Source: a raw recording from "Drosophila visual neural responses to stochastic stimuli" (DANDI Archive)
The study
The authors use two-photon imaging in the optic lobe of living fruit flies viewing visual stimuli. They alter ion channel expression in single cell types of the motion-detection circuit to ask how the timing of excitatory and inhibitory inputs to the direction-selective T4 and T5 cells relates to speed tuning.

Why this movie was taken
It is one recording of many, collected to compare visual responses of Mi1 neurons (excitatory medulla inputs to T4) in manipulated and control flies. This female carries RNAi against the potassium channel slowpoke in Mi1. Mi1 expresses GCaMP6f (brighter when calcium rises; 930 nm excitation). One fluorescence panel, grey scale. The clip is an excerpt (raw frames 1811-2590 of 11577), 0 to 59.69 s in clip time, 195 frames about 0.31 s apart, each averaging 4 raw frames, so faster changes are blurred. Times assume 13 Hz; the series header says 3 Hz, taken to be an error. Stimulus content and times are not stored; horizontal stripes or uniform flicker are probably stray stimulus light. Stored frames appear motion-corrected, which can leave black margins and jumps. 1 px smoothing, fixed contrast, enlarged 2x; bleaching not corrected. Scale and orientation unknown. The clip was not chosen for its content and may be uneventful.

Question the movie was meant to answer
Does calcium in the Mi1 neurons of this fly change during the visual session, and if so where, when and how quickly?

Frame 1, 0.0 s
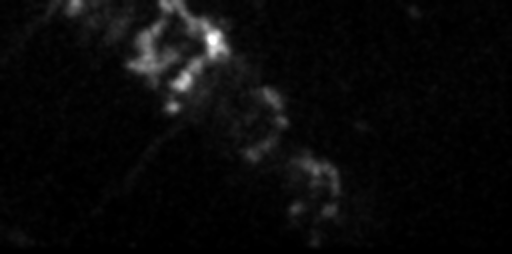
Mi1 neurons are being filmed in the fly's medulla, where each column of the visual map contains one Mi1 that branches in outer, middle and inner layers. In other work, a brightness increment releases Mi1 from inhibition driven by L1 and carried by glutamate-gated and, in part, GABA-gated chloride channels (PMC6845231). Mi1 then depolarizes, calcium enters through voltage-gated channels, and its inner terminals release acetylcholine onto T4 dendrites. Slowpoke, a calcium-activated BK potassium channel, would normally help repolarize the cell, so its knockdown could alter the size or duration of responses; this clip alone, without a control fly, cannot show that.

At this moment GCaMP6f outlines beaded, ring- or arch-shaped arbors in a diagonal row, probably the branches of Mi1 cells in neighbouring columns cut by the imaging plane, with the swellings as likely synaptic varicosities. A faint thin process near the first arbor is probably a connecting neurite. The layer cannot be identified with confidence. The first arbor, especially one varicosity, is much brighter than the two farther along the row. This could reflect higher calcium, but also more indicator, thicker membrane bundles or better focus. A single frame therefore gives only a reference state; later changes within each arbor will show whether these cells respond, and whether they do so together or column by column.

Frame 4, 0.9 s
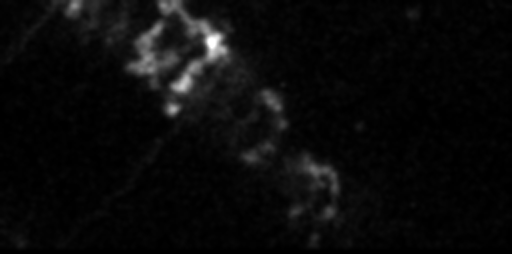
The Mi1 neurons show no clear calcium response over this first second. The brightest varicosity and the two dimmer arbors keep nearly the same GCaMP6f level, while the first arbor's end swelling brightens a little, which is too short a change to interpret. Because each frame averages about a third of a second, a brief transient could still be blurred away. The cells are either near a resting calcium level or held at a steady one, and the brighter arbor's lead over its neighbours is so far a stable difference, not a passing event.

The thin processes now stand out more sharply, one below the first arbor and another at the edge of the field. They run roughly parallel to each other and across the row of arbors, as expected of Mi1 axons linking layers within columns. They are so dim that chance variation in the few photons collected could account for their sharpening, so it need not mean calcium entering the axons.

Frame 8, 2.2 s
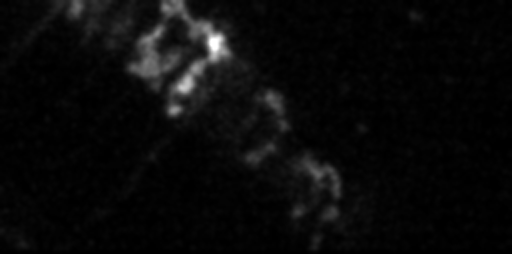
The Mi1 neurons still show no calcium response: over this 1.3 s the brightest varicosity and the beaded branch below it hold nearly the same GCaMP6f level, and the two dimmer arbors only fluctuate, with no rise shared across columns or confined to one. Either no effective brightness change is reaching these columns, or their responses are too small or brief to survive the averaging. Slowpoke knockdown has therefore not produced obvious spontaneous calcium surges here, though so short a stretch says little about its effect on visual responses.

The side of the first arbor opposite its brightest varicosity varies in how clearly its fine branches separate, without a net change in its signal. The thin processes also fade and partly return. Few photons per frame, with perhaps some slight movement, could produce both, and neither change gives evidence of calcium entry.

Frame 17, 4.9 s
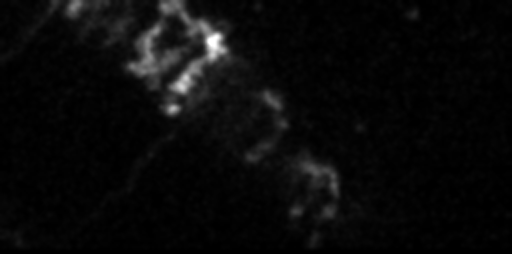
The middle arbor's Mi1 drifts down by nearly a tenth between 2.2 and 4.9 s, most clearly at its inner-end varicosities, the ones nearest the third arbor. A small fall in calcium is possible, but a gentle change of this size could also come from a depth shift. The third arbor shows no coordinated rise. In other work, Mi1 calcium in a 5 s full-field flash rises transiently and then settles to a plateau within 2 s (PMC6845231), so a large response to such a step would span several of these frames. None is seen here, although small or rapidly alternating responses could still average out.

In the first arbor, the brightest varicosity stays level while the beaded branch and end swelling climb slowly, by several per cent. A change confined to part of one arbor and taking seconds could be slow calcium accumulation or a gradual tilt. The thin neurite below the arbor is now traceable over a longer stretch, running from near the end swelling away from the row. Its course supports its being an Mi1 axon between layers, although its join to this arbor is not resolved.

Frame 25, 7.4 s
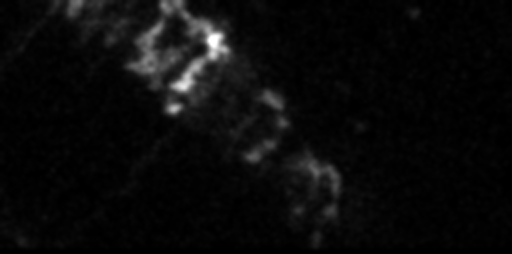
The middle arbor's Mi1 brightens as a unit while its neighbours do not, probably a calcium rise in one column. It is lowest around 5 to 6 s, then from about 6.8 s its inner-end varicosities gain roughly half their brightness, and the arbor as a whole is over a quarter brighter than its low point by 7.4 s. The outer swellings, the middle swelling and the faint strand on the arbor's open side all rise together, and the outline stays in place. Calcium spreading through a single neuron would do this, and each Mi1 reports its own point in visual space, so a response in one column is plausible. A depth shift is less likely, since it should also alter the arbors a short distance to either side.

The first arbor's brightest varicosity stays level. Its beaded branch and end swelling continue their slow climb, with no step matching the middle arbor's rise, and the third arbor's upper branch changes little. What drives the middle cell is unknown, because the stimulus is not recorded.

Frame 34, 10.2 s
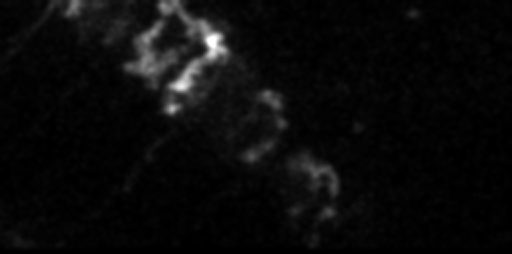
The middle arbor's Mi1 completes a transient, probably of calcium. The whole arbor peaks near 8.0 s, about 40% above its low level of 5 to 6 s, falls back through about 9.5 s, and is rising again by 10.2 s. Its inner-end, middle and outer swellings and the open-side strand share this time course without a change of outline, so the strand brightening and fading with them supports one cell's calcium rising and being cleared. The fall takes about 1.5 s, longer than GCaMP6f itself usually needs, so calcium probably stayed raised for part of that time. Reduced BK-driven repolarization could prolong it, but nothing here can separate that from continued visual input.

The first arbor shows no matching event: its brightest varicosity stays level and its beaded branch holds the level reached by 7.4 s. In the third arbor, the lower swelling nearest its tail brightens in a frame or two near 8.0 s, but the upper branch does not follow clearly. The response is therefore largely confined to one column.

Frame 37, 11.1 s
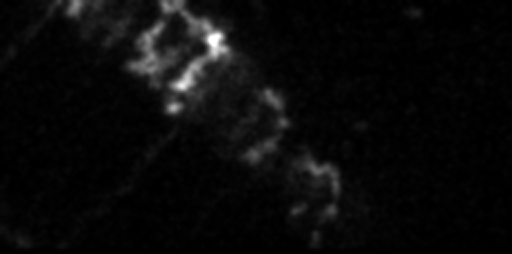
The middle arbor's Mi1 rises again, probably a second calcium increase about 3 s after the first. Between 10.2 and 11.1 s its inner-end, middle and outer swellings brighten together by about 15 to 20%, bringing the arbor back near its 8.0 s level, and the open-side strand strengthens with them. Two similar rises in the same cell with the same outline are easier to explain by repeated drive to one column than by tissue returning by chance to the same depth.

The first arbor does not take part: its brightest varicosity, beaded branch and end swelling stay within frame-to-frame flicker. The third arbor's upper branch changes little. Its small separate swelling sharpens and brightens, as do the presumed axon below the first arbor and the parallel process at the field's edge, but these are dim structures whose visibility varies with few photons per frame. They give no evidence of a response shared across columns.

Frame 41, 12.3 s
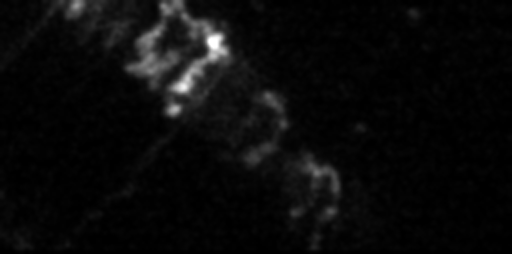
The middle arbor's Mi1 dims again after its 11.1 s peak, losing about an eighth of its brightness by 12.3 s. The swellings and the open-side strand, visible at 11.7 to 12.0 s and less distinct afterward, decline together, as expected if calcium is being pumped out of one cell. The first arbor's brightest varicosity, beaded branch and end swelling stay level, so the fall is not general bleaching or loss of laser power.

This interval also adds anatomy. At 12.3 s a very thin strand appears beside the first arbor's beaded branch, on the side facing the middle arbor, nearly in line with the presumed axon below. This suggests that the axon runs past the end swelling and alongside the arbor, probably as the shaft of this Mi1 or a neighbour, rather than ending at the swelling; where the branches leave it is not resolved. Its emergence beside constant varicosities need not mean a calcium change, since so thin a strand is near the limit of detection.

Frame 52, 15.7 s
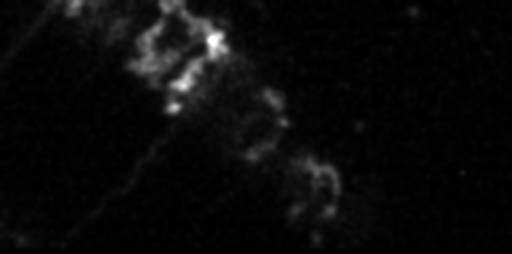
The middle arbor's Mi1 continues to lose signal, reaching a low near 15.1 s about a fifth below its 11.1 s peak, then begins to recover by 15.7 s. Calcium in this one cell probably falls over about 4 s, slower than its drop after 8.0 s, which suggests fading or reduced input rather than clearance alone. The separate swellings that replace its continuous curved branch fit this dimming, since the thin bridges between varicosities drop out first.

The first arbor's brightest varicosity and end swelling stay within flicker, and its beaded branch is at most slightly weaker. The third arbor's upper branch holds its level. There is no sign of calcium building up across these slowpoke-knockdown cells, although a stable, raised baseline would go unnoticed without a control.

The strand beside the beaded branch blurs into faint haze by about 13.5 s, while the presumed axon below is traceable along most of its course by 15.7 s. Single frames are too faint to confirm the continuity between them.

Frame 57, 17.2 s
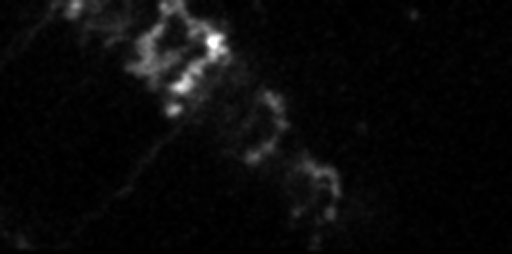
The middle arbor's Mi1 brightens by about an eighth from 15.7 to 17.2 s, as its swellings link again into a continuous curved branch. Its outer and inner-end swellings rise together while the first arbor stays within flicker, so this is probably another calcium increase in the one active column, slower than the rises before 8 and 11 s. The third arbor's inner strand and small isolated swelling weaken meanwhile. That opposite change shows that the two columns are not driven together, although a slight tilt could contribute to the third arbor's loss.

The presumed axon adds some anatomy. By 17.2 s its near stretch is distinct and points past the first arbor's end swelling, on the side facing the middle arbor, toward the haze beside the beaded branch. This strengthens the idea that the axon bypasses the swelling and continues alongside the arbor, although the join is still unresolved.

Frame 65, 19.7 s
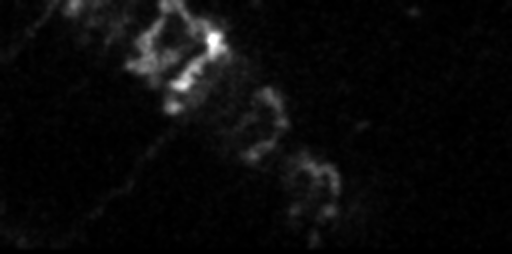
The middle arbor's Mi1 reaches another maximum near 19.1 s, about a quarter above its low of 15.1 s, and is only slightly dimmer by 19.7 s. The rise takes about 4 s and includes the outer and inner-end swellings and the open-side strand, which is clear at the peak. Calcium is probably raised through this whole cell, by visual drive or by activity of its own. The first arbor's brightest varicosity and beaded branch hold their level, and the third arbor's upper branch does not follow, so the change still belongs to one column.

The first arbor's presumed axon is faint in its near stretch after 17.2 s and stays traceable along a bent course farther out. So dim a neurite gains and loses apparent segments from photon noise, so these changes need not reflect calcium spreading along it. The bend may be part of its real course.

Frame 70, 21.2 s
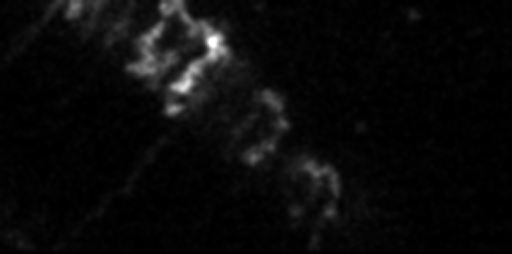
The middle arbor's Mi1 stays near its high level through 21.2 s, with only a small dip near 20.6 s. Calcium in this cell therefore probably remains raised for about 2 s after its 19.1 s peak, like a plateau, while the first arbor's brightest varicosity and beaded branch stay within flicker.

The frames add anatomy in two columns. At 21.2 s a faint, thin process can be made out below the middle arbor, roughly parallel to the first arbor's presumed axon, and it may be this Mi1's own axon leaving from the inner end. In the third arbor, the patch below its lower swelling stretches into a short strand pointing back to that swelling by 20.9 to 21.2 s, probably a similar axon, as expected if each column repeats the same plan, but the join is faint.

The first arbor's presumed axon, bent at 19.7 s, looks straighter by 21.2 s. A neurite would not reshape in a second, so slight movement during scanning, or noise along a dim line, probably exaggerates or hides the bend.

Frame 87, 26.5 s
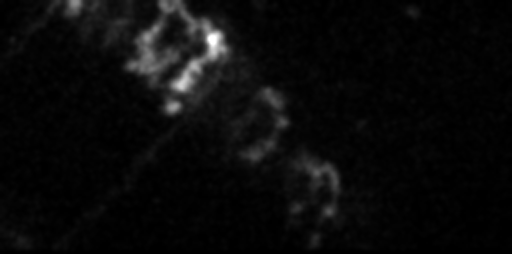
The middle arbor's Mi1 dims by about a sixth after 21.5 s, reaching a low near 24.6 s, and has regained much of the loss by 26.5 s. Its swellings and open-side strand fall and recover together with the outline unchanged, so calcium in this one cell probably drops and rises again. This low follows the one near 15.1 s by about 9 to 10 s, a first hint of rhythm. The first arbor's brightest varicosity, beaded branch and end swelling stay nearly level. The third arbor's lower swelling dips briefly near 23.4 s, too, but its upper branch shows no comparable cycle.

From about 24.6 s the near stretch of the first arbor's presumed axon is distinct, and by 26.5 s it points past the end swelling into a faint, nearly straight streak beside the beaded branch, on the side facing the middle arbor. This again supports a shaft that bypasses the swelling, although its branch points remain unresolved. The third arbor's possible axon shrinks back to an isolated patch after 22.2 s, so its link to the swelling above stays tentative.

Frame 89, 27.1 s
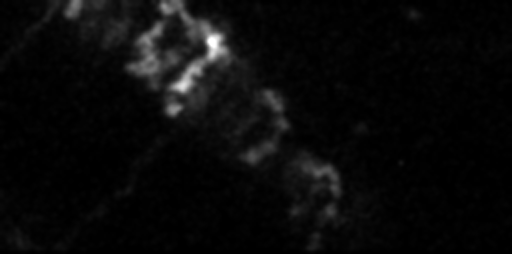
The middle arbor's Mi1 is slightly brighter at 27.1 than at 26.5 s, probably continuing its recovery from the low near 24.6 s, although a change this small over 0.6 s is hardly larger than the flicker. The first arbor's brightest varicosity and beaded branch stay level, and the third arbor's upper branch does not rise clearly.

The first arbor's presumed axon, nearly straight at 26.5 s, looks kinked by 27.1 s, while the streak beside the beaded branch spreads into a diffuse patch next to the end swelling. The kink lies where a bend appeared at 19.7 s, so it is probably part of the axon's real course. Slight movement during scanning or photon noise can make it look sharper or straighter from frame to frame.

By 27.1 s a faint neck appears between the end swelling and the beaded branch. The swelling is therefore probably a terminal varicosity of that branch, which would fit an axon passing beside it, although one frame cannot settle the connection.

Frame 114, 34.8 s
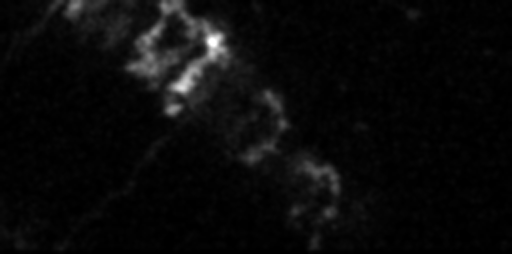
The middle arbor's Mi1 reaches a broad maximum at about 27.5 to 29 s, stays fairly high until about 31 s, then settles about a tenth lower by 32 s. Its swellings and open-side strand change together, while the first arbor's brightest varicosity and beaded branch drift down by no more than a few per cent. The maxima in this cell near 11, 19 and 28 s are about 8 to 10 s apart, so calcium there probably follows a slow rhythm. Repeating visual stimulation is a likely driver, because Mi1 in most other flies filmed for the study brightens with a period of about 10 s, but the stimulus here is unrecorded and a rhythm generated within the cell cannot be excluded.

A faint neck between the first arbor's beaded branch and end swelling reappears at 28.3 s and again by 33.5 to 34.8 s, which strengthens the idea that the swelling is a terminal varicosity of that branch. The near stretch of the presumed axon stays traceable toward the side of the swelling facing the middle arbor, supporting a bypassing shaft.

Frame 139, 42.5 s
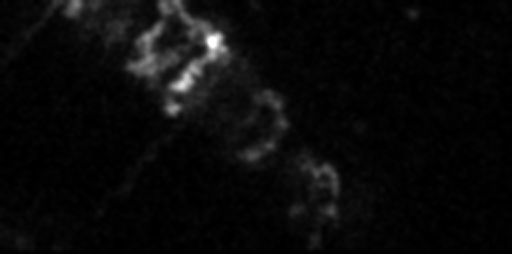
The middle arbor's Mi1 climbs gently to another maximum near 40.0 s, then falls by about a tenth by 42.5 s. The change is smaller than the rise near 8 s, but the arbor's open-side strand is again clearest near 40.0 s, at the peak, and weakens afterward. Strand and swellings varying together suggest that they belong to one cell whose calcium rises and falls, about 11 s after its previous maximum. The first arbor's brightest varicosity and beaded branch show no such cycle. The third arbor's upper branch dims slowly, by somewhat less than a tenth, and bleaching or a gradual tilt could explain that as well as falling calcium.

The first arbor's presumed axon is traceable over a long stretch at 37.2 s. At 40.0 s it runs toward the side of the end swelling facing the middle arbor, again supporting a shaft that bypasses the swelling. By 42.5 s its far stretch is harder to follow. The third arbor's upper branch shows as a small loop, probably a standing part of its outline that becomes clearer in some frames.

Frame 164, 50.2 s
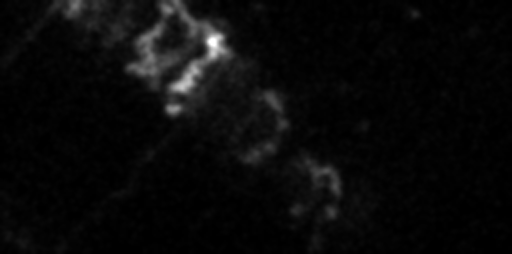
The middle arbor's Mi1 holds a lower level, rises slightly near 46 s, and then weakens to a low near 49.8 s. Its calcium rhythm, if it continues, is smaller and less regular here. The third arbor's upper branch also loses several per cent, and the first arbor's beaded branch a few per cent, so bleaching or slow tissue drift probably contributes to the middle arbor's fainter, more broken look at 50.2 s. The brightest varicosity stays level, but its centre is saturated, so it is a poor guide to bleaching.

The first arbor's presumed axon adds anatomy. At 44.9 s, and again at 50.2 s, it can be followed from near the end swelling almost to the field's edge, toward a faint haze. Such a long, mostly unbranched course fits an Mi1 shaft crossing between layers; the haze might be arbor in another layer, but this is a guess. The kink seen at 50.2 s recurs at the same place as in earlier frames, so it is probably a real bend in the axon.

Below the third arbor, the patch again stretches into a faint strand toward the lower swelling, modestly supporting a similar axon in that column.

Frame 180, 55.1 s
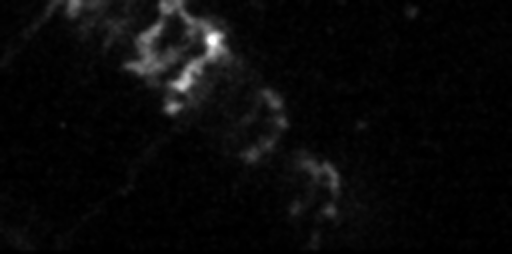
The middle arbor's Mi1 goes through a small rise and fall: about a tenth up from 52.3 s to a peak near 53.5 s, then down again by 55.1 s. Its open-side strand, visible at 51.1 s, is clear from 52.6 to 54.2 s and fades by 55.1 s, much as the swellings do. A shared time course suggests a weak calcium increase in this one column, although the change is near the limit of detection. The first arbor's brightest varicosity and beaded branch decline by several per cent without a matching peak, consistent with bleaching or drift.

The open-side strand appears as a fairly straight process linking toward both ends of the curved branch. Because it brightens and dims with the arbor, it is probably a branch of the same Mi1 that closes the ring, though its exact connections remain unresolved.

The first arbor's presumed axon looks straighter at 51.7 s and kinked at 53.5 and 55.1 s. A neurite would not remodel this fast; a standing bend, seen more or less clearly through slight movement and noise, explains it better.

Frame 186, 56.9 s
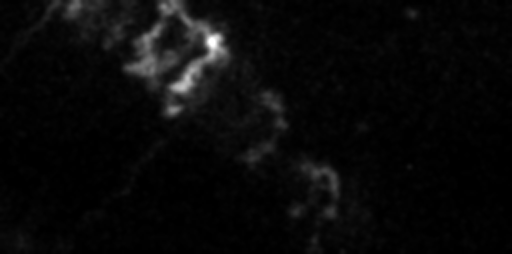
The middle arbor's Mi1 dims further, by about a tenth or slightly more, reaching its lowest level of the clip so far near 56.6 s. Its outer, middle and inner-end swellings and open-side strand weaken together, so calcium in this cell probably falls as the small rise near 53.5 s ends. The first arbor's brightest varicosity and beaded branch change little over the same 1.8 s, so general bleaching cannot produce so quick a drop. A local depth shift remains possible, but the outline does not move.

The first arbor's presumed axon looks nearly straight at 55.4 s and again at 56.3 s, and is bent by 56.9 s at about the same place as at 55.1 s. The recurring position points to a real bend, with slight movement during scanning changing how sharp it looks.

Below the third arbor, a faint strand again reaches toward the lower swelling by 56.6 to 56.9 s, modestly supporting an axon in that column. The parallel process at the field's edge is also sharp at 56.9 s, but it is too dim for one frame to show a calcium change.

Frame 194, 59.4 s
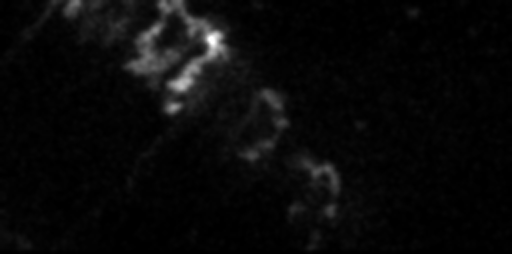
The middle arbor's Mi1 brightens again, by about a fifth between 56.9 and 58.5 s, then fluctuates near that level to 59.4 s. Its low near 56.6 s and this recovery within about 2 s resemble the rise before 8 s, although weaker, and the first arbor's brightest varicosity and beaded branch slip slightly instead of rising. A calcium increase in this one column is therefore the likeliest reading. The third arbor's upper branch stays low. Over the clip, the middle cell has varied repeatedly while its neighbours have not followed, but without stimulus times or a control fly this says nothing firm about the knockdown's effect.

The middle arbor's open-side strand is sharp at 59.4 s, running nearly straight from the outer end of the curved branch toward its inner end. It probably belongs to this Mi1 and closes the ring. The first arbor's presumed axon, long at 57.2 s, looks bent again with its far stretch lost at 59.4 s; in so dim a neurite, slight movement and photon noise are enough to explain this.

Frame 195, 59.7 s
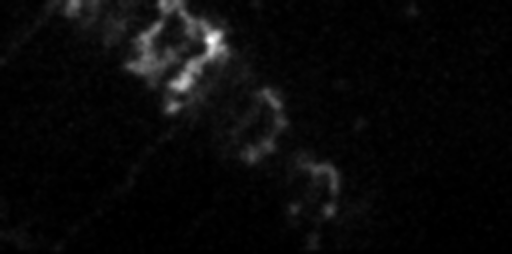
The Mi1 neurons show no further calcium change in this last 0.3 s beyond flicker. The middle arbor is only marginally brighter, so its recovery from the low near 56.6 s is neither clearly continuing nor reversing. The first arbor's brightest varicosity and beaded branch hold their level, and its end swelling is only slightly dimmer, within its usual flicker. One averaged frame cannot resolve a fast or weak visual response.

The first arbor's presumed axon, bent and cut short at 59.4 s, can now be followed almost to the field's edge, though it is very faint. This supports a long shaft leaving the arbor, while its change within one frame fits slight movement or photon noise rather than a change in the axon. The middle arbor's open-side strand, sharp at 59.4 s, has blurred; at this brightness that need not mean it has moved or lost calcium. The third arbor's small isolated swelling tightens into a compact spot, too small a change to interpret.

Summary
In other work, each medulla column contains one Mi1 neuron. A brightness increment releases it from inhibition driven by L1, carried by glutamate-gated and partly GABA-gated chloride channels (PMC6845231); calcium enters, and its terminals release acetylcholine onto T4 dendrites. Slowpoke BK channels would normally help repolarize the cell; here their expression is targeted by RNAi.

GCaMP6f shows three beaded, ring- or arch-shaped arbors, probably belonging to neighbouring columns. The middle arbor brightens and dims repeatedly as a unit, together with a faint axon that is probably its own, while its neighbours do not follow. It rises about 40% from 5 to 8 s, falls by 9.5 s, peaks again near 11, 19, 28 and 40 s, and is lowest near 56.6 s. Its outline hardly changes, so calcium in one Mi1 explains this better than depth shifts, though no calcium-insensitive marker proves it.

The first arbor is brightest throughout. Its beaded branch and end swelling climb slowly over the first 7 s, and the arbor then loses roughly a tenth by the end. The third arbor's upper branch loses about a fifth. Bleaching and slow drift probably explain much of these declines.

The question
The movie answers this partly: yes, probably, in the middle Mi1 only. Its clearest maxima come at intervals of roughly 8 to 11 s, apart from the extra one at 8 s. The fastest rises, near 7 to 8 s and 10 to 11 s, take about 1 s, and the falls take about 1.5 to 4 s; the rise to 19.1 s takes about 4 s. Changes are less regular after about 30 s. No comparable cycle appears in the first or third arbor, although the centre of the brightest varicosity is saturated and could hide a rise.

The rhythm may be visual: four of five other Mi1 recordings from the study vary with a period of about 10 s, and far more strongly, including both other slowpoke-knockdown flies and two of three controls. The third control is nearly flat, so weak responses here cannot be assigned to the knockdown. Stimulus times are missing, so latency cannot be measured, and 0.31 s averaging hides faster signals.

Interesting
1. One Mi1 appears active between two nearly silent neighbours. The stimulus may reach only its part of visual space, or the neighbours may be unresponsive, perhaps with the bright first cell holding high calcium. The one-column pattern is clear; its cause is a guess. Mapping receptive fields in the same cells, with a co-expressed calcium-insensitive red marker, would test this.

2. A long, thin neurite passes the first arbor's end swelling and continues as a streak beside the beaded branch. It keeps a real bend along its course, although slight movement changes how sharp the bend looks. The swelling may be a terminal varicosity beside the main shaft. I am fairly confident of the course, but less so of the connections. Sparse single-cell labelling or electron microscopy could trace them.

3. The arbors surround dim centres, and a faint strand crosses the middle arbor's open side, brightening with it (for example at 19.1 and 53.5 s). The strand is probably a branch of the same Mi1 closing the ring. In the larva, Mi1 surrounds the R7 and R8 growth cones at the column's core (PMC12346307), so the adult rings may wrap column-centre neurites too, but that is a guess. Co-labelling other columnar neurons and volumetric imaging could test it.

